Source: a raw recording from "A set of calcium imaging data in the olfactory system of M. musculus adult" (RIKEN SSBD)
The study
The authors use in vivo two-photon GCaMP imaging at several stages of the mouse olfactory system (sensory neurons, their axon terminals in glomeruli, mitral/tufted cells) to compare activity during nasal airflow and during odors at several dilutions.

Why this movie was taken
It is one trial of a series made to follow single sniff cycles during odor exposure. A living, tracheotomized mouse receives artificial sniffing (one cycle per 0.6 s, inferred, about 6 frames) and acetophenone 1:100 (inferred from the file label) for 12 s. Onset at about 55 s is inferred, not recorded, which would put the end near 67 s. GCaMP3 (brighter when calcium rises) is in mitral/tufted cells, probably dendrites in glomeruli (inferred). Both panels show the same 366 x 24 µm strip, 0.66 µm per pixel. Top: fluorescence, gray. Bottom: dF/F against the mean of 48-53 s: black no change, red +30%, yellow +80%, white +150% or more, blue -25%, cyan -50%; 4 µm blur, detector offset not subtracted. 276 frames, 0.101 s apart, each the mean of 3 scans, cover 48.0-75.8 s of an 81 s recording. Motion and bleaching are not corrected.

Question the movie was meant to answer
Does fluorescence in this strip change around the odor exposure or with the sniff cycle and, if so, where, when and in which direction?

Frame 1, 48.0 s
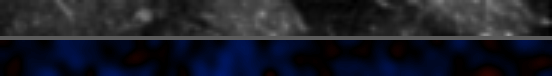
Mitral and tufted cells, the output neurons of the olfactory bulb, are at rest here, before the inferred odor onset. Each normally sends one apical dendrite into a single glomerulus, where it branches into a tuft and receives glutamate from sensory axons that share one odorant receptor. Depolarization opens calcium channels and NMDA receptors, and GCaMP3 brightens as calcium rises. Periglomerular and other interneurons can hold this output down, so an odor may excite one glomerulus while suppressing its neighbor. Airflow alone can also drive sensory neurons, partly through their mechanical sensitivity, so artificial sniffing may already impose a rhythm that acetophenone then alters.

The labeled neuropil forms broad, finely textured patches, probably dendritic tufts of separate glomeruli, divided by a darker gap where few labeled processes run. Toward one end, a thin oblique process looks like a dendrite, and a compact bright spot about 10 µm across could be a small cell body or a dendrite cut in cross-section.

Calcium signal sits near or slightly below its baseline mean across most of the strip, with only small, scattered increases and no glomerulus strongly active. The shallow dip could be a low point of the sniff cycle, slow drift or noise; one frame cannot separate these.

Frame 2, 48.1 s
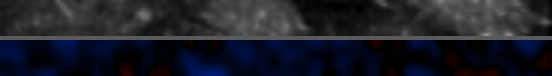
The mitral and tufted cells stay at rest, with no glomerulus starting a response over this 0.1 s, about a sixth of the inferred sniff cycle. GCaMP3 signal remains slightly below its baseline mean over much of the strip, while the faint increases vanish from some places and appear in others without following a tuft, the dendrite or the compact bright spot. GCaMP3 usually takes a few hundred milliseconds to decay after calcium falls, so patches that come and go this fast are more likely photon noise than local dendritic calcium signals.

The shallow dip, about 4%, persists in the tuft before the dark gap and in the neuropil around the thin dendrite, while the tuft-like patch beyond the gap averages only about 1% below its mean. A low point in sniff-driven input reaching some glomeruli and not others would fit, but so would slight tissue movement. Bleaching alone is a poor explanation, because it would leave these early frames above the 48-53 s mean, not below it. A sniff rhythm would have to show as a rise and fall repeating about every six frames.

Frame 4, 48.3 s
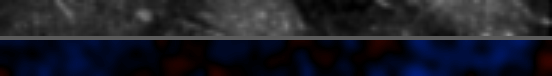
The mitral and tufted cells are still at rest, but the tuft-like patch beyond the dark gap may now be slightly quieter than its neighbor. At 48.1 s its GCaMP3 signal was a mixture of small dips and rises; over the next 0.2 s it settled below baseline across nearly its whole width, roughly 80 µm. The other large patch stays closer to its mean, with scattered rises around it and in the gap.

A dip that fills one patch for two frames is less like photon noise than the earlier speckle. If real, it could reflect calcium being cleared between sniffs, when receptor input to that glomerulus falls; dendrites of cells sharing a glomerulus would be expected to decline together. The change is only about a tenth or less, though, and a slight shift in focus could produce it, so suppression cannot be claimed. Recovery and recurrence about every 0.6 s would support sniff coupling.

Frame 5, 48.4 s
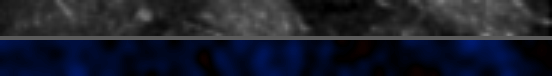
The mitral and tufted cell dendrites are still unstimulated, and the small calcium dip is now shared across the strip. Over this 0.1 s the tuft-like patch before the dark gap fell below baseline too, losing most of its scattered rises, while the patch beyond the gap stayed low. This weakens my 48.3 s suggestion that one glomerulus was quieter than its neighbor; the difference did not last.

A dip shared by separate tufts points to a common cause. Airflow-driven receptor input could be at its trough in many glomeruli at once, with GCaMP3 signal decaying as dendrites clear calcium, but a slight focus shift would also dim them together. The gap stays nearer baseline, but its dim signal, with detector offset included, would mute any fractional change, so it cannot decide between these. The strip has leaned low for about 0.4 s; a sniff rhythm should soon lift it, whereas continued dimness would favor drift.

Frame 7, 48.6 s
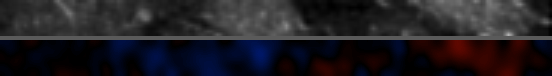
The glomerulus beyond the dark gap has probably received a pulse of input, the first candidate for a sniff-driven response in this trial. Its mitral and tufted dendrites, below baseline at 48.4 s, showed mixed rises 0.1 s later and now hold a small GCaMP3 increase, about 5% on average and near 10% at the strongest spots, across most of the roughly 70-80 µm patch. That is a swing of about 9 percentage points in 0.2 s. The tuft before the gap stays low, while the neuropil around the thin dendrite only returns to about baseline.

A rise that builds over two frames and follows one tuft is unlike the earlier speckle. No odor is expected yet, so airflow may be driving this glomerulus's sensory axons, whose glutamate would depolarize all dendrites sharing it and let calcium in. This split weakens the case for a uniform dip or slow drift across the strip, although uneven tissue movement could still brighten one patch. One rise is not a rhythm; decay and another rise near 49.2 s would support sniff coupling.

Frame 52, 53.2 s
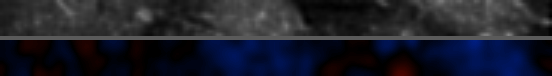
The far glomerulus has been following single sniffs of odor-free air. Since 48.6 s, GCaMP3 signal in its mitral and tufted dendrites has risen and fallen about every 0.6 s, with peaks near 49.2, 49.8, 50.4, 51.0, 51.6, 52.2 and 52.8 s, each swinging only about 8 percentage points on average. It is now about 5% below its mean, in the trough after the latest peak. The regular spacing favors airflow-driven receptor input, followed by calcium clearance between sniffs. In other work, air movement alone locks sensory neurons to the sniff, partly through mechanosensation [PMC7378796].

The neuropil around the thin dendrite shows a weaker rhythm of the same period, peaking about 0.1 s later (52.9 s on the latest sniff), so its cells may use a different phase of the sniff.

The tuft before the gap behaves differently. Its swings are larger but irregular, from about 10% below baseline at 51.3 s to 17% above at 51.7 s, with another rise near 52.6 s, and show no reliable 0.6 s rhythm. Spontaneous bursting or fluctuating inhibition may dominate there. Separate glomeruli thus keep their own timing, which a strip-wide drift or movement would not produce.

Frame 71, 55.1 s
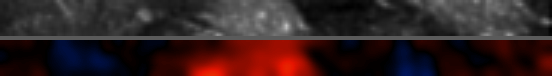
The mitral and tufted dendrites before the dark gap have probably just received a strong pulse of receptor input, the largest calcium rise so far. Their GCaMP3 signal rose to about 16% near 53.7 s and 10% at 54.5 s, then sagged until 55.0 s. It then jumped within one frame to about 20% across the tuft, exceeding 30% at two foci. The focus away from the gap was already up at 55.0 s, so some dendrites may have been driven earlier or harder.

The process beyond the far tuft, flat within about 2-4% until now, gains about 10% in the same frame. Two structures with different resting behavior starting together points to a new shared drive more than to another of this tuft's irregular swings, whose spacing (0.8 s, then 0.6 s) does not keep sniff time.

The far tuft meanwhile keeps its small airflow rhythm, peaking near 53.5, 54.1 and 54.6 s, dipping by 55.0 s and barely recovering now, while the neuropil near the thin dendrite is low. This selectivity argues against a strip-wide shift.

The timing fits acetophenone arriving, but onset is only inferred; larger rises on successive sniffs would favor odor.

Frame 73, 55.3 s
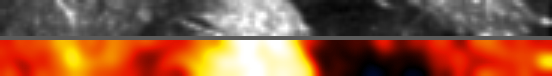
The mitral and tufted cells are now responding strongly, probably to the first sniff carrying acetophenone. In the tuft before the dark gap, GCaMP3 signal climbs from about 20% to roughly 90% and then to 150% or more at its core in 0.2 s, so the rise I called a pulse at 55.1 s was only its leading edge. Calcium is still entering faster than it is cleared, as expected if many sensory axons release glutamate together and recurrent excitation within the glomerulus adds to it.

Other dendrites join at different times. The far tuft gains about 30% mostly in the first 0.1 s, then slows, at the moment its own airflow rhythm was due to peak; the neuropil around the thin dendrite gains most in the second, with that dendrite reaching about 70-80%. Each had a similar order before odor, so the delay may belong to the glomeruli's sniff timing as much as to receptor sensitivity or inhibition. The process beyond the far tuft passes 60%. The compact bright spot gains only about 20%, less than the neuropil beside it, and the gap stays within about 7% of baseline, so the tissue did not simply shift or brighten everywhere. This far exceeds the earlier fluctuations, though odor timing remains inferred.

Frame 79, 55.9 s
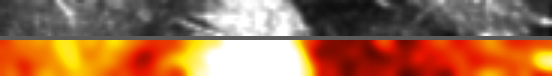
The far glomerulus has probably taken in a second sniff of input. In its mitral and tufted dendrites, GCaMP3 signal falls from about 30% at 55.3-55.4 s to roughly 20% at 55.6 s, then returns to about 40% by 55.9 s. This second rise begins about 0.6 s after the first, on the same spacing as its small airflow pulses before odor but far larger: receptor input still comes in pulses, and calcium is partly cleared between them.

The neuropil around the thin dendrite peaks later, near 55.5 s, at 70-110%, then falls to about 50% in its outer part and 70-80% in the dendrite, where it is just turning up, so it seems to follow the same rhythm with a lag.

The tuft before the gap stays above 150%, where the ratio is clipped, but its plain fluorescence sags by a few percent to 55.7 s and rises about 12% by 55.9 s, in step with the far tuft. Its clipped core shrinks and widens again at the same times. This glomerulus is therefore probably sniff-driven too, on top of a large summed calcium load.

The gap creeps up to about 20% even as the far tuft falls, possibly from sparse processes or out-of-focus light.

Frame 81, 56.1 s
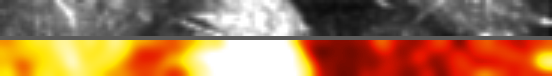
The neuropil around the thin dendrite has now probably received its own second sniff of input, supporting my 55.9 s suggestion that it follows the rhythm with a lag. Its GCaMP3 signal climbs from about 50-60% to 75-90% in 0.2 s, with the dendrite passing 100%. It is high again about 0.6 s after its 55.5 s peak, just as the far tuft stops rising and slips back toward 30%. Dendrites on the same sniff cycle are thus out of step, much as they were in odor-free air, so the lag probably reflects how these glomeruli follow airflow more than their odor sensitivity. Opposite changes also argue against a shared focus shift.

The second peak matches the first (about 115% in the dendrite), but it starts from about 70% instead of from rest, so this sniff adds less than half as much signal. Calcium and GCaMP3 had not recovered between sniffs, and the input itself may already be weakening. The compact bright spot rises to about 35-40%, possibly from light spilling over from its neighbors. The tuft before the gap stays clipped, and the gap itself remains only weakly raised.

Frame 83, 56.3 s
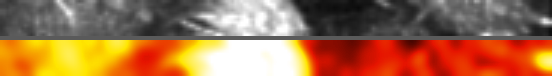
The far glomerulus has probably cleared calcium from its second sniff and may be starting a third. GCaMP3 signal in its mitral and tufted dendrites falls from about 30% to 24% by 56.2 s, then recovers to about 33% one frame later. That low comes about 0.6 s after the previous one, continuing the spacing seen since before the odor, so sniff coupling is well supported.

The neuropil around the thin dendrite is now in its falling phase: the dendrite drops from just over 110% to about 90%, and its outer side sinks toward 60%. It thus keeps its lag behind the far tuft.

In the tuft before the gap, a small patch of the core falls just below 150%, and its plain fluorescence, less clipped than the ratio, has dropped about 9% since 55.9 s. Calcium there also decays between sniffs, though only by a small part of its load.

The bright process beyond the far tuft stays near 85-95% on average, sagging only slightly while that tuft loses a large part of its response. It shares the sniff rhythm but clears less between sniffs, perhaps because its input lasts longer or its calcium is removed more slowly.

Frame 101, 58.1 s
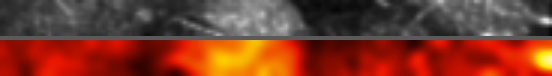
The mitral and tufted cells have probably passed from a strong onset response into partial adaptation while the odor, by the inferred timing, continues. About three sniffs on, GCaMP3 signal in the tuft before the gap has fallen from above 150% to roughly 60%, and the neuropil around the thin dendrite from about 75-115% to 20-30%. Desensitizing sensory neurons, presynaptic inhibition of their axon terminals or interneuron inhibition of the dendrites could each cause this; after 30 s of odor in other work, habituation lay mainly in the sensory neurons [PMC4585128].

The far tuft adapts much less: it rises from about 17% at 57.4 s to nearly 40%, falls to about 15% at 58.0 s and turns up again, keeping the 0.6 s spacing. The process beyond it stays near or above 100% at its core, so bleaching or lost odor cannot easily explain the decline elsewhere.

The tuft before the gap comes down in steps. It drops steeply from 57.2 s, holds near 95-100% with a faint rebound at 57.5-57.7 s, then sinks again. Each sniff probably still delivers some input, which slows the fall briefly, but less and less replaces the calcium being cleared.

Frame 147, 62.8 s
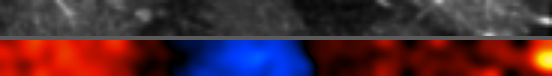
The mitral and tufted cells before the dark gap have gone from the strongest excitation in the strip to suppression, while acetophenone is, by the inferred timing, still present. Their GCaMP3 signal crossed baseline near 59.4 s, leveled off by about 61.5 s and now sits about 20-25% below, barely changing over a whole sniff. Desensitized axons could stop driving it, but falling below baseline also requires losing resting or airflow-driven calcium, through reduced ongoing receptor input, interneuron inhibition or an after-hyperpolarization following intense firing. In other imaging, suppressed mitral/tufted calcium nearly always came with reduced glutamate input [PMC8059884]; glutamate was not imaged here. The dip follows this tuft's border while neighboring structures stay in view, so a general focus shift explains it poorly; local bleaching remains possible, and recovery would count against it.

The other dendrites still follow single sniffs. The far tuft climbs from about 14% to 36% by 62.4 s and falls back, while the neuropil around the thin dendrite peaks at about 40% some 0.2 s later, well below its onset peaks. That neuropil nearly missed the previous sniff, reaching only 23% near 61.9 s although the far tuft pulsed normally, so one glomerulus can fail on a cycle that drives another. The process beyond the far tuft stays near 100% at its core, with a ripple on each sniff.

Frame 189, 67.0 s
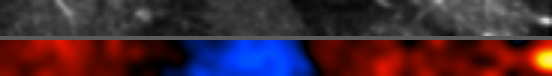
The mitral and tufted cells have settled into a steady odor-period state in which suppression and sniff-locked excitation coexist in neighboring glomeruli. The tuft before the dark gap still sits about 24% below baseline, with no clear rhythm or recovery after four more seconds. Its plateau argues against progressive bleaching and fits sustained inhibition or loss of receptor drive, though only recovery after the odor could separate these from a lasting loss of signal.

The far tuft shows one complete sniff response: GCaMP3 signal climbs from about 11% to 36% within 0.2 s, then falls to 13% over the next 0.3 s. Input is thus brief, and calcium is largely cleared before the next sniff. Its peaks have stayed at 35-41% since 62.5 s, so this glomerulus has adapted little. The neuropil around the thin dendrite peaks 0.1-0.2 s later, keeping its lag, but its size varies from sniff to sniff: about 47% near 66.2 s and 33% on this one. The process beyond the far tuft remains near or above 100% at its core.

Acetophenone should end about now by the inferred timing, but no offset response is visible yet.

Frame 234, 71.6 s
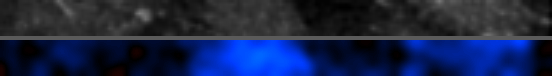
The mitral and tufted cells have lost their odor-driven excitation, as expected once acetophenone stops reaching the receptors. The far tuft's last large pulse peaked at 66.7 s; the next, due near 67.3 s, failed, and its GCaMP3 signal ran down through baseline to about 17% below by 68.1 s. The process beyond it fell from near 80% on average to below 10% by 68.0 s, and the neuropil around the thin dendrite reached baseline near 67.8 s and then sank slightly below. At the gap's border with the far tuft, a patch raised about 16% during the odor instead rose to about 28% near 67.6 s before fading by 69 s. These processes may be released from inhibition as the odor ends, or simply decay more slowly.

The far glomerulus now rests about 10-20% below baseline, yet still follows sniffs: shallow rises, including one near 71.4 s, recur about every 0.6 s at about 60% of their pre-odor size. Its axons therefore probably still respond to airflow, more weakly, while adaptation, lingering inhibition or after-hyperpolarization lowers its resting calcium.

The tuft before the gap sank from about 23% to 26% below baseline after the odor and remains there. Its suppression therefore does not need ongoing odor. The baseline-level neighbors argue against uniform bleaching, but without recovery, local bleaching remains possible.

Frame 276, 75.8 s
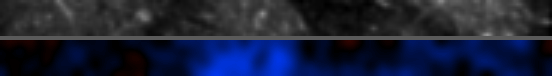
The mitral and tufted cells are slowly coming out of their post-odor suppression, but recovery is incomplete in the glomerulus driven hardest at onset. GCaMP3 signal in the far tuft climbs from about 15% to 5-7% below baseline, while the tuft before the gap goes from about 26% to 17% below. Fading inhibition or after-hyperpolarization, or receptors regaining their response to airflow, could each restore resting calcium over seconds.

The tuft before the gap recovers unevenly. A narrow spot inside it jumps within about 0.2 s at 74.2 s, from about 25% to 10% below baseline, decays over the next second and jumps again at 75.4 s, while the rest of the tuft lifts only a few percent. The same spot led this tuft's irregular rises before the odor, near 51.7 and 53.7 s, so one cell's dendrites are probably resuming spontaneous bursts ahead of their neighbors. Returning activity argues against bleaching as the whole cause of the dip; a slight focus shift fits the repeated rise and decay poorly.

The far tuft keeps its small sniff rhythm as it recovers, with lifts near 73.8, 74.4, 75.0 and 75.6 s. Airflow is thus still driving it, while the neuropil around the thin dendrite stays near baseline.

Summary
Mitral and tufted dendrites in a glomerulus share receptor input, so calcium and GCaMP3 signal should rise together when sensory axons release glutamate. From 48 to 55 s, before the inferred odor, the far tuft already pulsed every 0.6 s by about 8 percentage points and the neuropil around the thin dendrite followed more weakly about 0.1 s later, while the tuft before the dark gap fluctuated irregularly. Near 55.1 s, probably as acetophenone arrived, most dendrites responded within 0.3 s. The tuft before the gap passed 150%, came down in sniff-spaced steps to about 60% by 58.1 s, crossed baseline near 59.4 s and settled 20-25% below. The far tuft and the neuropil around the thin dendrite rose and fell with single sniffs. The process beyond the far tuft held near or above 100% at its core, with a ripple on each sniff, and decayed between about 67.1 and 68 s, supporting the inferred odor end. Afterward the far tuft dipped about 17% below baseline and mostly recovered by 75.8 s, still pulsing weakly, while the tuft before the gap was only starting to recover. Adaptation and inhibition probably shaped these differences, but neither was measured.

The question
Yes: fluorescence changes both around the odor and with the sniff cycle. It rises from 55.1 to 55.9 s in nearly all labeled structures, least in the gap and compact spot. It then diverges: sustained excitation in the process beyond the far tuft, pulsing in the far tuft and the neuropil near the thin dendrite, and suppression before the gap (from 59.4 s to the end). Sniff coupling is clear in the far tuft before, during and after the odor, with average swings of about 8, 21 and 5 percentage points, and in the neuropil near the dendrite before and during it. The tuft before the gap shows it only during its onset response, as 0.6 s ripples in plain fluorescence where the ratio is clipped. Three repeat trials of the same strip show the same pattern. Sniff and odor times are inferred and no blank trial was available, so the movie cannot prove cause.

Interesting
1. The most strongly excited tuft became the most suppressed, and stayed below baseline over eight seconds after the inferred odor end. The reversal is clear and repeats in all four trials. In the others, its starting fluorescence is within about 10% of this trial's, and one spot resumes bursting at 74.2 s, so lasting bleaching is unlikely to explain it. Its axons may desensitize, or intense firing may recruit inhibition or after-hyperpolarization; in other work, suppressed mitral/tufted calcium usually came with reduced glutamate input [PMC8059884]. Axon-terminal or glutamate imaging and GABA-receptor block would separate these.

2. The neuropil near the thin dendrite lags the far tuft by 0.1-0.2 s, both in odor-free air and during odor. The lag therefore does not need the odor, and may reflect different mechanosensory timing, inhibition or cell type, since mitral and tufted cells lock to the sniff differently [PMC7378796]. The mean lag repeats across trials, its cause is a guess. Faster imaging with recorded airflow, across concentrations, would test whether odor shifts it.

3. The process beyond the far tuft kept high calcium while its neighbors pulsed deeply or adapted, then lost it within about a second, whereas a patch at the gap's border with the far tuft briefly rose from about 16% to 28% as the odor ended. Both may belong to other glomeruli or cell types, and the patch may be released from inhibition. The responses repeat across trials; the identities are guesses. Tracing them in a z-stack and labeling mitral and tufted cells separately would identify them.

